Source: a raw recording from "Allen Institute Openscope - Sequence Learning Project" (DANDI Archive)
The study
Head-fixed mice on a running wheel passively watch three 2 s greyscale natural clips (A, B, C) while two-photon imaging covers four visual cortical areas at two depths. Random-order sessions come before and after training on repeated A-B-C. The project asks whether neurons come to predict a learned sequence, and whether this is common to several areas.

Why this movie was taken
One recording of many, not chosen for its content. Awake female 688425 (148 days, Cux2-CreERT2;Camk2a-tTA;Ai93), third training session, 54 min in: random order after 500 A-B-C repeats. Posteromedial visual cortex, 175 µm deep; GCaMP6f in upper-layer excitatory neurons brightens with firing. Left: fluorescence, fixed contrast. Right: dF/F against each pixel's clip median, 0 to +57%; flickering speckle is noise. 142 frames, 0-59.32 s, about 0.42 s apart, each averaging 4 raw frames; 1.2 µm pixels, smoothed, motion-corrected by the authors, no bleaching correction. Their cell segmentation failed. 2 s stimuli back to back from -1.2 s: A, grey, B, A, grey, C, grey, C, B, grey, C, B, B, B, A, B, B, B, C, grey, grey, grey, B, B, B, A, B, B, C, A, grey. Running (cm/s, 3 s means): 13 14 13 6 5 3 1 3 0 3 5 3 9 12 16 17 12 15 9 12.

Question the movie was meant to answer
Which cells brighten, when, and does this relate to clip, grey screen or running?

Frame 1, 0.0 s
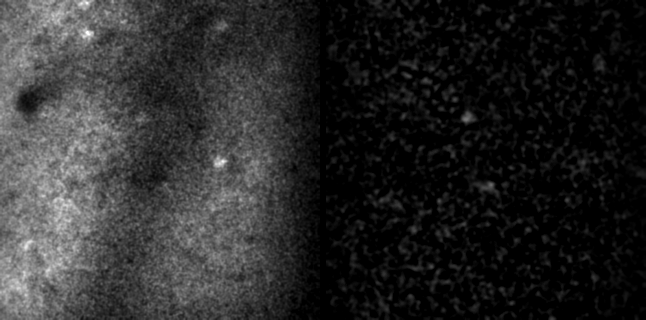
This is layer 2/3 of posteromedial cortex, a higher visual area, in an awake mouse that is running at about 13 cm/s. Excitatory pyramidal neurons here combine visual input with feedback and running-related signals, and in other work they typically fire sparsely. Each spike burst lets calcium in through voltage-gated channels. GCaMP6f binds it and brightens within roughly a tenth of a second, then fades over several tenths, so each frame blurs together any closely spaced spikes. After 500 A-B-C repeats, random order tests whether cells follow a clip, grey screen, running or a learned expectation.

Clip A has been on for 1.2 s, and the population is mostly near its usual level. Diffuse fluorescence from dendrites and axons dominates, crossed by a dark band that is probably the shadow of a surface vessel; the compact dark spot is probably a vessel in cross-section. A few cell-sized spots are bright in fluorescence, but the most prominent central one shows no clear dF/F rise, so its brightness is steady, perhaps from high resting calcium or indicator level. Two weak, compact dF/F rises near the dark band probably mark modestly active cells or processes. One frame cannot tie them to clip A or running.

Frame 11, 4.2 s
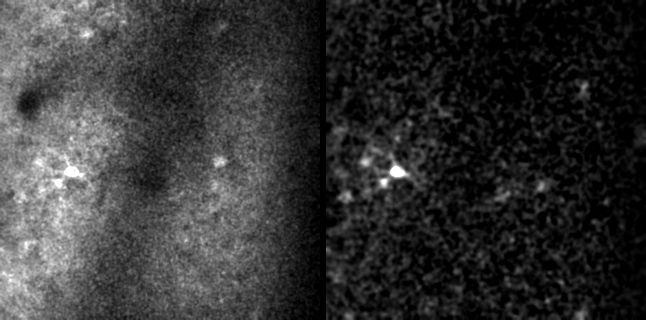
Different layer 2/3 neurons fire in brief turns, and about 1.4 s into clip B a local group becomes strongly active. One cell on the far side of the dark band and another at the field edge beside the vessel are already bright at 0.4 s, 1.6 s into A, so they began firing before the switch to grey; both fade within a second. During grey, a second cell near that edge brightens, weakens, then recovers as B begins; another beside the dark band turns on during grey and is quiet by 3.4 s. At 3.8 s, 1.0 s into B, two further edge cells peak.

By 4.2 s all of these have largely faded, and a previously silent cell has jumped to the top of the dF/F scale within 0.4 s. Its triangular body and short processes suggest a pyramidal soma with calcium in its proximal dendrites, probably after a spike burst. Adjacent spots and surrounding neuropil also rise, perhaps from shared input or the cell's own dendrites. A focus shift is less likely because the steady central cell and vessel look unchanged.

Running stays near 13–14 cm/s, so average speed does not explain the turnover; one B presentation cannot establish B tuning.

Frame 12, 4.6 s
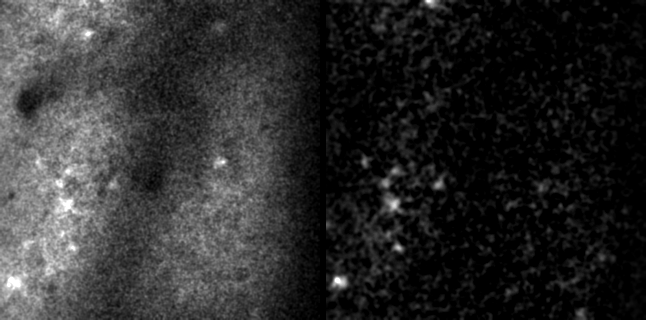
Activity has passed from one set of layer 2/3 neurons to another within 0.4 s, 1.8 s into clip B. The triangular cell has dropped from the top of the dF/F scale to a faint remnant. If this is calcium decay, it had a short burst and then stopped firing, with calcium pumped out and GCaMP6f releasing it. Its bright neighbour also weakened, though less. Meanwhile a cell just beyond them brightens, with hints of short processes, and another near the field edge rises higher still. Smaller rises appear beside the dark band, and a cell at the opposite field edge also turns on.

Different cells may prefer different moments of the clip, but this is one presentation. Running still averages about 14 cm/s over these seconds, so it does not obviously explain the exchange.

The steady central cell keeps its contrast and the fine texture of the tissue has not slid sideways, so nothing points to a shift of the imaged plane, although a very small axial movement cannot be excluded.

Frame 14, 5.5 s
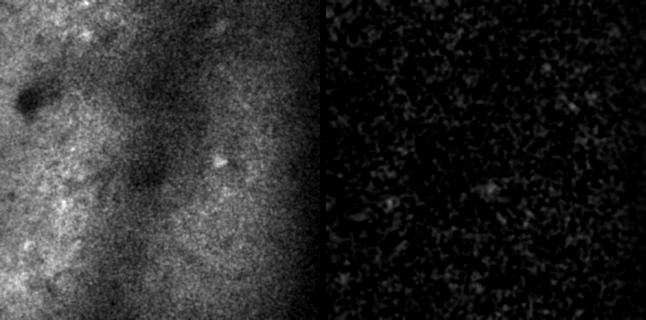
The local group of layer 2/3 neurons has gone quiet as clip B gives way to clip A at 4.8 s, and no comparable group replaces it in A's first 0.7 s. Most of the fall happens by 5.0 s: the strong cell near the field edge drops from the top of the dF/F scale to a faint remnant, and the cluster shrinks to a few weak spots. By 5.5 s only a trace remains. If this is calcium decay, firing probably stopped around the end of B, leaving pumps to clear calcium and GCaMP6f to unbind it.

One cell near the opposite field edge, beyond the dark band, flashes at 5.0 s and is gone by 5.5 s, too brief and isolated to call an A response.

The steady central cell stays bright, so signal was not lost everywhere, and GCaMP6f can fade this fast once firing stops, so no movement is needed to explain the loss. Running stays near 14 cm/s on average, so it does not obviously explain the quieting. Repeats must show whether B drove the group.

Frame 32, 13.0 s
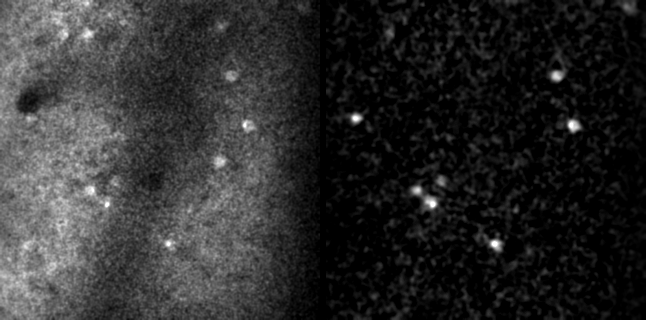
Layer 2/3 neurons now show their first repeated patterns, in two different clips. At 6.3–6.7 s, 1.5–1.9 s into A, the field-edge cell beside the vessel and the far-side cell fire again, as they did 1.6 s into the previous A, joined by a slender cell. A is therefore quiet only at first.

At 9.3 s, 0.5 s into C, another far-side cell peaks, and a cell beside the dark band and one at the field corner also brighten. By 10.5 s, late in C, the far-side cell has weakened. It is silent during grey at 11.8 s, but all three are active at 13.0 s, about 0.2 s into C, as candidate C-onset cells.

Another cell lower down is bright through both greys, off late in C, and still strong 0.9 s into the first C, too long for lingering calcium alone, so it probably keeps firing across the switch. Two cells beside the band are strong in the second grey but not the first here; one of them also fired in the grey at 0.8–2.8 s.

Running fell from about 13 to 5–6 cm/s, but slowing alone does not explain the on-off-on cycle. The dimmer centres in two somas are probably nuclei excluding GCaMP6f. Two Cs cannot establish tuning or prediction.

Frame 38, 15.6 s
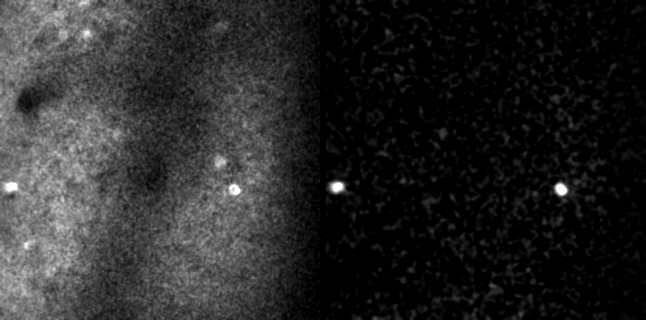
Layer 2/3 activity runs as a relay through the second C: the early-C set fades and a different cell takes over before B. The C-onset cell on the far side peaks at 13.5 s, 0.7 s into C, close to its 0.5 s peak in the first C, and the same corner cell rises with it; both are faint by 13.9 s. A cell at the opposite corner outlasts them, peaking at 13.5–13.9 s, as it also did 0.9 s into the first C. The lower cell climbs from late grey to 13.0 s, then is gone by 13.9 s, so it probably fires briefly around the grey-to-C switch rather than only holding calcium from grey.

Late in C, a cell near the vessel stays at the top of the dF/F scale at 14.3 and 14.7 s, then falls to a trace as B begins at 14.8 s. After a near-silent moment, two cells jump to the top by 15.6 s, 0.8 s into B, probably each from a spike burst; one has a dim centre, probably its nucleus.

Averaged running only slows from about 5 to 3 cm/s, too gradual to explain such turnover. The steady central cell argues against a large focus change. Only further repeats can show whether these two cells follow B.

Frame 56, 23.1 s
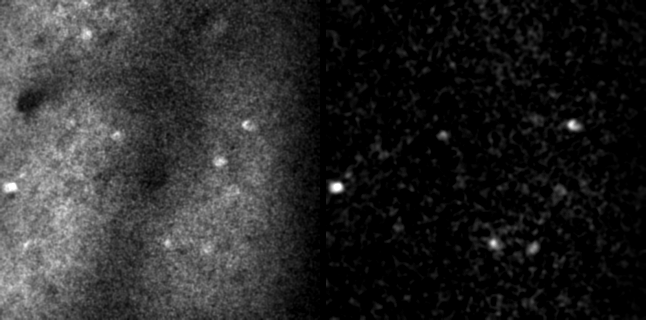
Layer 2/3 neurons now repeat a whole sequence across C and the following B. At 19.4 s, 0.6 s into the third C, the far-side C-onset cell is active for the third time. At 20.2–20.6 s, late in C, the cell near the vessel reaches the top of the dF/F scale, at the same moment as late in the second C. By 21.9 s, 1.1 s into B, it is a trace and both cells active at 15.6 s are at the top again, having faded by 16.8 s and stayed quiet in grey and C. This repetition suggests stimulus-locked drive.

Both of these Bs followed C, so the pair could encode B, the C-to-B change or both. At 23.1 s, 0.3 s into a B after B, one member is bright; it dipped at 22.7 s and then rose, so it is firing again rather than only holding calcium. The other is nearly gone. The C-onset cell is also active, which weakens exclusive C tuning.

A cell beside the dark band peaks in grey at 17.2–18.5 s, the same cell that was strong in the grey before the second C. Averaged running stays at 1–3 cm/s, so it does not obviously explain these exchanges.

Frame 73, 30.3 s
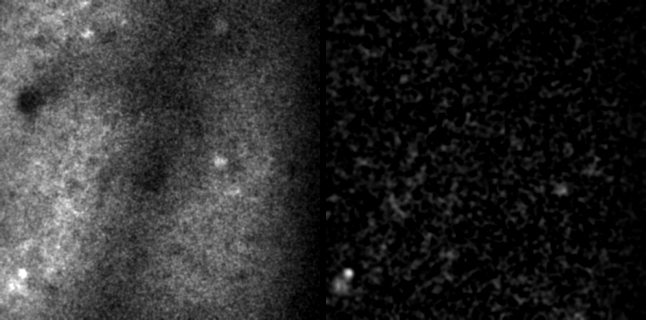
Layer 2/3 activity is sustained by repeated B, then pauses when A comes. The edge member of the B pair is at the top of the dF/F scale in the second and third Bs, dipping between them. Its partner beside the steady central cell peaks again at 23.6–24.4 s, 0.8–1.6 s into the second B, but only glows in the third. The edge cell is already falling at 26.5 s, just before A, and is a trace by 26.9 s, so its decline need not be caused by A.

The first second of A is nearly silent, but at 28.2–28.6 s, 1.4–1.8 s in, the field-edge cell beside the vessel and the far-side cell flash, as they did late in both earlier As. A thus recruits a few cells at a late, repeatable moment.

In the next B the edge cell stays quiet, yet its partner fires strongly at 29.9 s, 1.1 s in. That partner therefore needs neither C nor B beforehand, and B after A, the trained order, does not silence it; the edge cell's silence could still reflect context or expectation.

A corner cell is active 1.7 s into the third B and again late in this one, now with a diffuse neighbour, making it a late-B candidate. Running averages only 0–3 cm/s.

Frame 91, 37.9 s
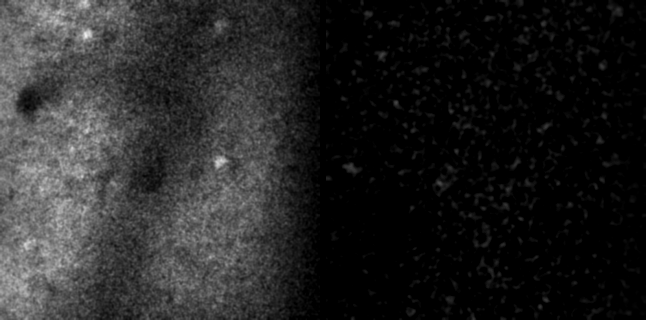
Layer 2/3 neurons change which cells carry clip B, then almost all fall quiet in grey. The pair that dominated the earlier Bs is silent in both of these. Instead, cells last seen in the first B return at similar moments: an edge cell 1.2 s in, at 32.0 s, then a cell farther into the field and one beside the steady central cell at 32.4 s. In the next B two edge cells peak at 33.7 s, 0.9 s in, and the same inner two follow at 34.5 s. This order matches 3.8–4.6 s. Running was 13–14 cm/s then and only 3–5 now, so speed alone does not choose the set.

Another cell peaks 0.5 s into C, with faint extensions that may be calcium-filled processes, while the far-side C-onset cell rises only weakly and its companion beside the band stays silent. This C followed B, the trained order, rather than grey. Late in C, a previously faint cell reaches the top at 36.2 s and the late-C cell near the vessel rises less than before.

By 37.9 s, 1.1 s into grey, diffuse fluorescence has dropped below its median on both sides of the band. It sank similarly in grey at 17.2–18.5 s during slow running, so reduced visual drive to dendrites and axons is likelier than the rise in running from 3 to 9 cm/s, though blood absorption could contribute.

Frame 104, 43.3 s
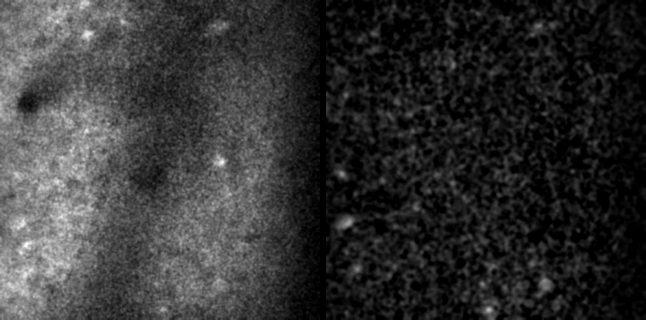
Layer 2/3 neurons stay sparse through the rest of a 6 s grey period, then the local network brightens more broadly as B returns at 42.8 s. Grey is not silent: from 39.1 s, 0.3 s into its second 2 s block, an edge cell rises to the top of the dF/F scale and stays there until 40.0 s, while two cells near the vessel flash more weakly. By 40.4 s the vessel pair is gone and the edge cell is faint, consistent with internally driven bursts, some lasting about a second.

Another cell peaks at 40.8 s, is nearly quiet at 41.7 s and strong again at 42.5 s, still in grey, so its glow early in B is not a B-onset response; it was also active in the first grey. The beside-band cell of earlier greys joins it at 41.2–41.7 s. By 42.9–43.3 s two cells at the lower edge have brightened, and diffuse neuropil fluorescence has risen across the field, probably from renewed visual input to dendrites and axons. Averaged running had already climbed from 9 to 12 cm/s while neuropil stayed low, which weakens running as the sole cause, but its further rise to 16 or blood absorption could contribute.

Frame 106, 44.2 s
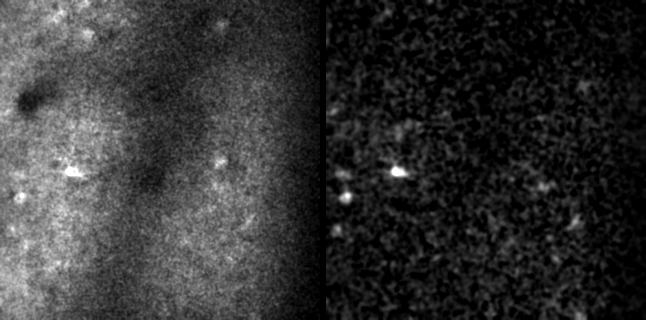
Layer 2/3 neurons hand activity on within 0.4 s again as B continues. At 43.8 s, 1 s into B, a cell near the edge that had only glowed weakly reaches the top of the dF/F scale, with a second edge cell also strong; by 44.2 s both have weakened, as a neighbour farther into the field jumps from near-silence to the top and a third cell beside them brightens. The two lower-edge cells seen early in B have already faded by 43.8 s. This fits short spike bursts in different cells at different moments of the clip.

The new cell's tapered body suggests a soma with calcium in a proximal dendrite. It occupies the same place as the triangular cell and fires at the same 1.4 s into a B after grey. The two edge cells had also led it in the first B, at 1.0 s. This repeated order is strong evidence that these neurons are locked to moments of B, here at fast running both times.

Running averages about 16 cm/s, but chance brain movement would not reproduce the same cells in the same order 40 s apart.

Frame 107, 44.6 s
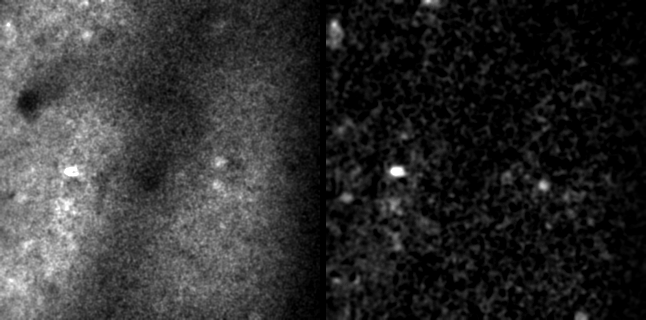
One upper-layer neuron keeps its calcium high as its neighbours go quiet, 1.8 s into B. The tapered cell is still at the top of the dF/F scale after 0.4 s, so it probably kept firing or fired again. In the first B, the same cell had already collapsed by this moment, so its drive begins at a similar point in the clip but its burst length varies between trials. The third cell beside it drops from strong to moderate, so the group did not fire as one.

The cell beside the steady central one, only a smear at 44.2 s, is now compact and moderately bright. It also rose late in B at 4.2, 32.4 and 34.5 s, when averaged running was 3–14 cm/s; it is now about 16. That makes it a late-B cell rather than a running cell. It is not the B-pair member that also lies near the steady cell.

A corner cell and a spot at the field edge also brighten. One faint patch below the tapered cell is where another neuron fired 1.8 s into the first B, so it is probably that cell answering more weakly.

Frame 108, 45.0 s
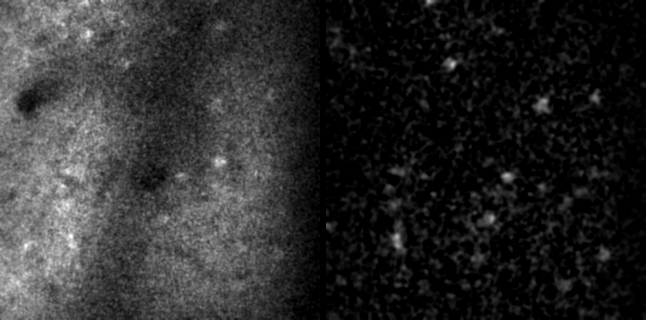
Layer 2/3 activity shifts from one strong cell to a scattered, weaker set as B gives way to a second B at 44.8 s. The tapered cell falls from the top of the dF/F scale to a faint smear within 0.4 s. The far-side C-onset cell fell almost as steeply at 13.5–13.9 s, so fast calcium clearance after firing stops can account for the drop. The cell beside the steady central one also falls to a faint glow, which fits a late-B response ending, and the corner cell fades.

About half a dozen cell-sized spots rise moderately on both sides of the dark band. An elongated one below the tapered cell was already faintly active. It and a far-side spot also rose at 34.9 s, when B gave way to C, and some of this set was active at the B-to-B switch at 32.8 s during slow running. These cells may therefore mark the end of B rather than the clip restarting.

The steady cell stays bright and the tissue texture is stable, so although running averages 16–17 cm/s, slight axial movement is possible but not needed.

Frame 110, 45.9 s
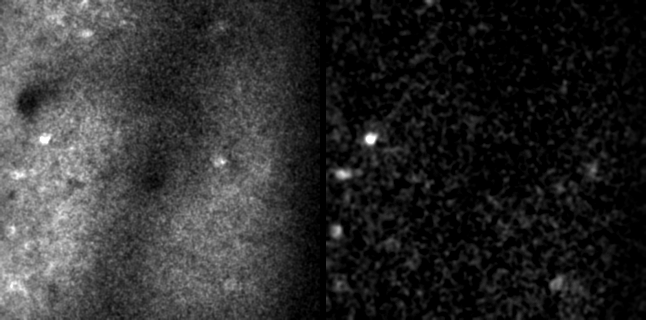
Layer 2/3 activity narrows from a scattered weak set to a few strong cells as the second B in a row continues. By 45.4 s, 0.6 s into the clip, nearly all the moderate spots have vanished together on both sides of the dark band, while the edge cell that led the previous B fires strongly again. At 45.9 s it is still strong, and a cell between it and the vessel, which rose weakly at this moment of the previous B, has jumped to the top of the dF/F scale, probably from its own burst. A second edge cell stays moderately active.

These two edge cells also peaked together 0.9–1.0 s into Bs at 3.8, 33.7 and 43.8 s, after grey or B and with running from 3 to 16 cm/s. They are not the pair that dominated the Bs from 14.8 to 26.8 s; that pair is now silent or nearly so. The same clip can therefore engage different cells at different times, perhaps because gaze, arousal or adaptation differs.

The near-simultaneous loss of the scattered spots fits an end-of-B response that stops once the clip restarts.

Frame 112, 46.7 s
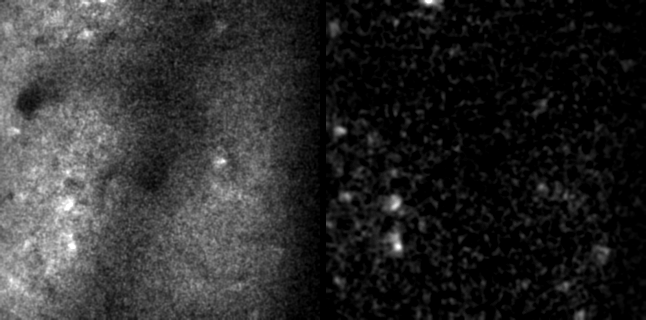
Layer 2/3 activity passes through two more handovers as the second B in a row nears its end. The cell near the vessel falls in steps, from the top of the dF/F scale at 45.9 s to moderate at 46.3 s and nearly gone at 46.7 s, as expected for calcium clearing after a burst. An edge cell flashes at 46.3 s, 1.5 s into B, as the tapered cell rises more weakly, and both have faded by the next frame.

By 46.7 s two cells farther into the field become strong. One is crescent-shaped, perhaps around a nucleus excluding GCaMP6f; the other is a compact spot with a diffuse extension, perhaps a dendrite. The order repeats the previous B to within a frame: the same flashing cell and tapered cell rose at 1.4 s, and the crescent cell by 1.8 s. What differs is strength, since the tapered cell now gives less than half its earlier signal.

The late-B cell beside the steady one also rises only about half as much, so response size varies more than timing. Running averages 17 cm/s in both Bs, so it does not explain the change.

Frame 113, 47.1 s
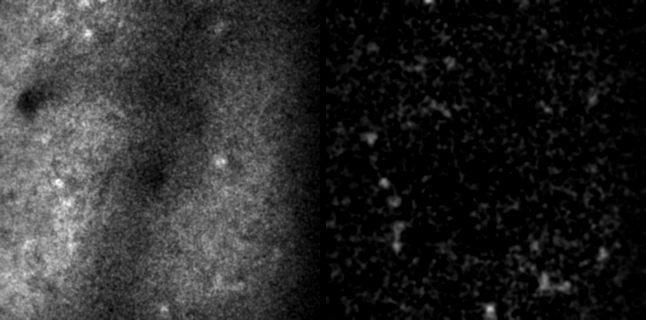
Layer 2/3 activity spreads from a few strong cells to a scattered, weaker set as a third B begins at 46.8 s. By 47.1 s the crescent-shaped cell has dimmed to a faint ring, which supports a soma whose nucleus excludes GCaMP6f. The compact spot below it also falls to a moderate glow, still joined to its diffuse extension, so that extension could be its dendrite or a close neighbour. Both keep some signal, as expected if firing slowed and calcium is being cleared. Two cells nearer the edge disappear more abruptly.

Small spots appear moderately bright near the vessel and above the crescent cell, and others rise across the dark band and at the lower edge. The two lower-edge cells also brightened 0.1–0.5 s into the B that followed grey, so they are candidates for responding to B's start, while other spots may be the tail of the preceding B. Neither group is reliable: the lower-edge cells were not active just after the previous B-to-B switch. The steady cell stays bright, and running averages 17 cm/s, about the same as before the switch.

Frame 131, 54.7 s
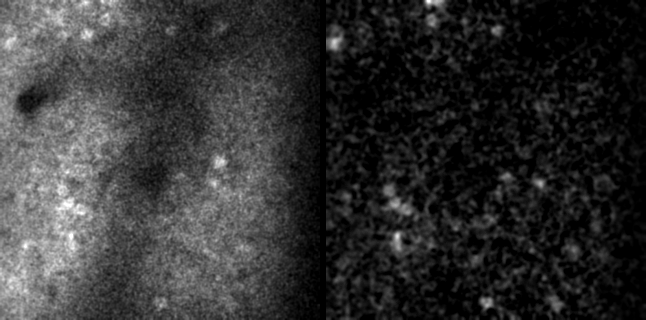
Layer 2/3 neurons fall quiet early in A again, then run through the B order twice. At 48.4 s, late in B, a cell group away from the edge and an edge cell are active; both are off 0.8 s into A. Near-silence also opened the earlier As after B, during slow and fast running. It does not last: at 50.5 s, 1.7 s in, the field-edge cell beside the vessel nears the top of the dF/F scale and the far-side cell rises, the fourth A in which both fire 1.4–2.0 s into the clip.

In the B after A, the leading edge cell rises at 51.7 s, the flashing edge cell of earlier Bs reaches the top at 52.2 s with the tapered cell, and the crescent and late-B cells follow at 52.6 s. This is the trained order, so an expected B does not silence these cells, which weakens general suppression. The same order recurs in the next B: 53.4–53.9, 54.3 and 54.7 s.

By 54.7 s, just before C, the inner group is active and diffuse neuropil has risen, as it did about 1.4 s into the Bs at 4.2 and 44.2 s. Averaged running slows from 15 to 9 cm/s, so faster running is an unlikely cause; shared late-B input fits better.

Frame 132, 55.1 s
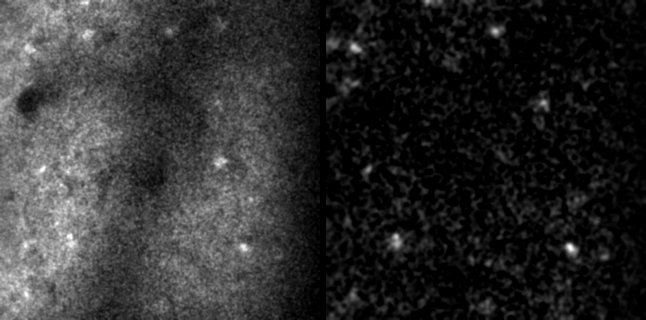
Layer 2/3 activity switches sets as B gives way to C at 54.8 s, and a far-side cell that showed only a faint glow late in B becomes one of the strongest cells 0.3 s into C. It lies well away from the C-onset cell, which stays silent, as does that cell's companion beside the dark band. Both were strong in the three Cs that followed grey and weak or absent in the two that followed B. They may need the change from grey, adapt to the preceding clip, or be reduced when C is expected after B; two trials cannot separate these. The newly active far-side cell also glowed 0.5 s into the previous C, and its earlier glow means that firing may have begun before the clip changed.

The late-B cell beside the steady one drops to background, consistent with its drive ending with B. Three neighbouring cells of the returning group vanish together, while the elongated one just below keeps its calcium, now as a compact soma-like spot. Diffuse neuropil also subsides.

The steady cell remains bright, and running averages about 9 cm/s.

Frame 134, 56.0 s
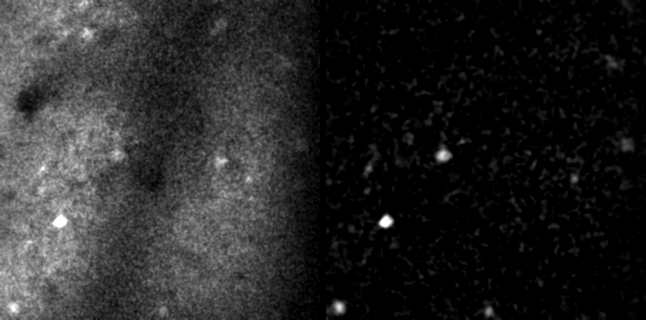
Layer 2/3 neurons pass activity through two sets as C unfolds, each holding the lead for about 0.4 s. By 55.5 s, 0.7 s into the clip, the far-side cell and the last elongated cell of the returning group have vanished, while a slender cell that had only glowed weakly and a corner cell become very bright and a lower-edge cell rises. By 56.0 s the slender cell is a trace and the other two are fading more gradually, as expected for calcium clearing. A previously silent cell has jumped to the top of the dF/F scale, 1.2 s into C, probably after a spike burst, and a tapered cell beside the dark band builds over two frames, suggesting continued firing. Both were also the strong cells 1.0–1.4 s into the previous C, at 35.8–36.2 s, which makes them late-C candidates.

The corner cell is the one that peaked 0.7–1.1 s into the first two Cs. It was silent in the third C and weak in the fourth, so its timing is C-locked but its strength varies, after grey or after B alike.

Averaged running, about 9 cm/s, cannot resolve these changes.

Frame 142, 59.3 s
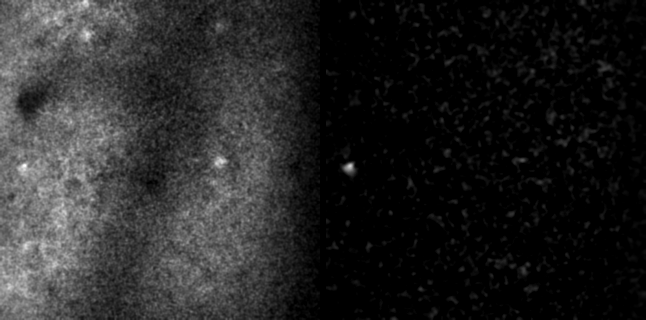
Layer 2/3 neurons again fall nearly silent early in clip A, then a few cells fire in turn as A ends and grey returns. The strong late-C cell stays at the top of the dF/F scale at 56.4 s, probably from continued firing, while the tapered cell fades; the cell near the vessel, late-C in earlier trials, flashes at 56.8 s as C ends. All are gone by 57.2 s, 0.4 s into A. Only weak spots follow, and neuropil sinks below its median by 58.1 s. This A follows C, whereas earlier quiet As followed B, so A itself probably recruits few of these cells at first.

At 58.5 s, 1.7 s into A and still before grey, the field-edge cell beside the vessel and the far-side cell begin to rise, and the far-side cell peaks at 58.9 s. This is their fifth firing in five As, always late in the clip, whether grey or B follows and at slow or fast running. They are therefore late-A cells rather than cells answering A's offset.

By 59.3 s both are gone and another edge cell is bright in grey, where it also glowed at 38.3–38.7 s. The steady cell and vessel change little, arguing against a focus shift. Running averages 9–12 cm/s.

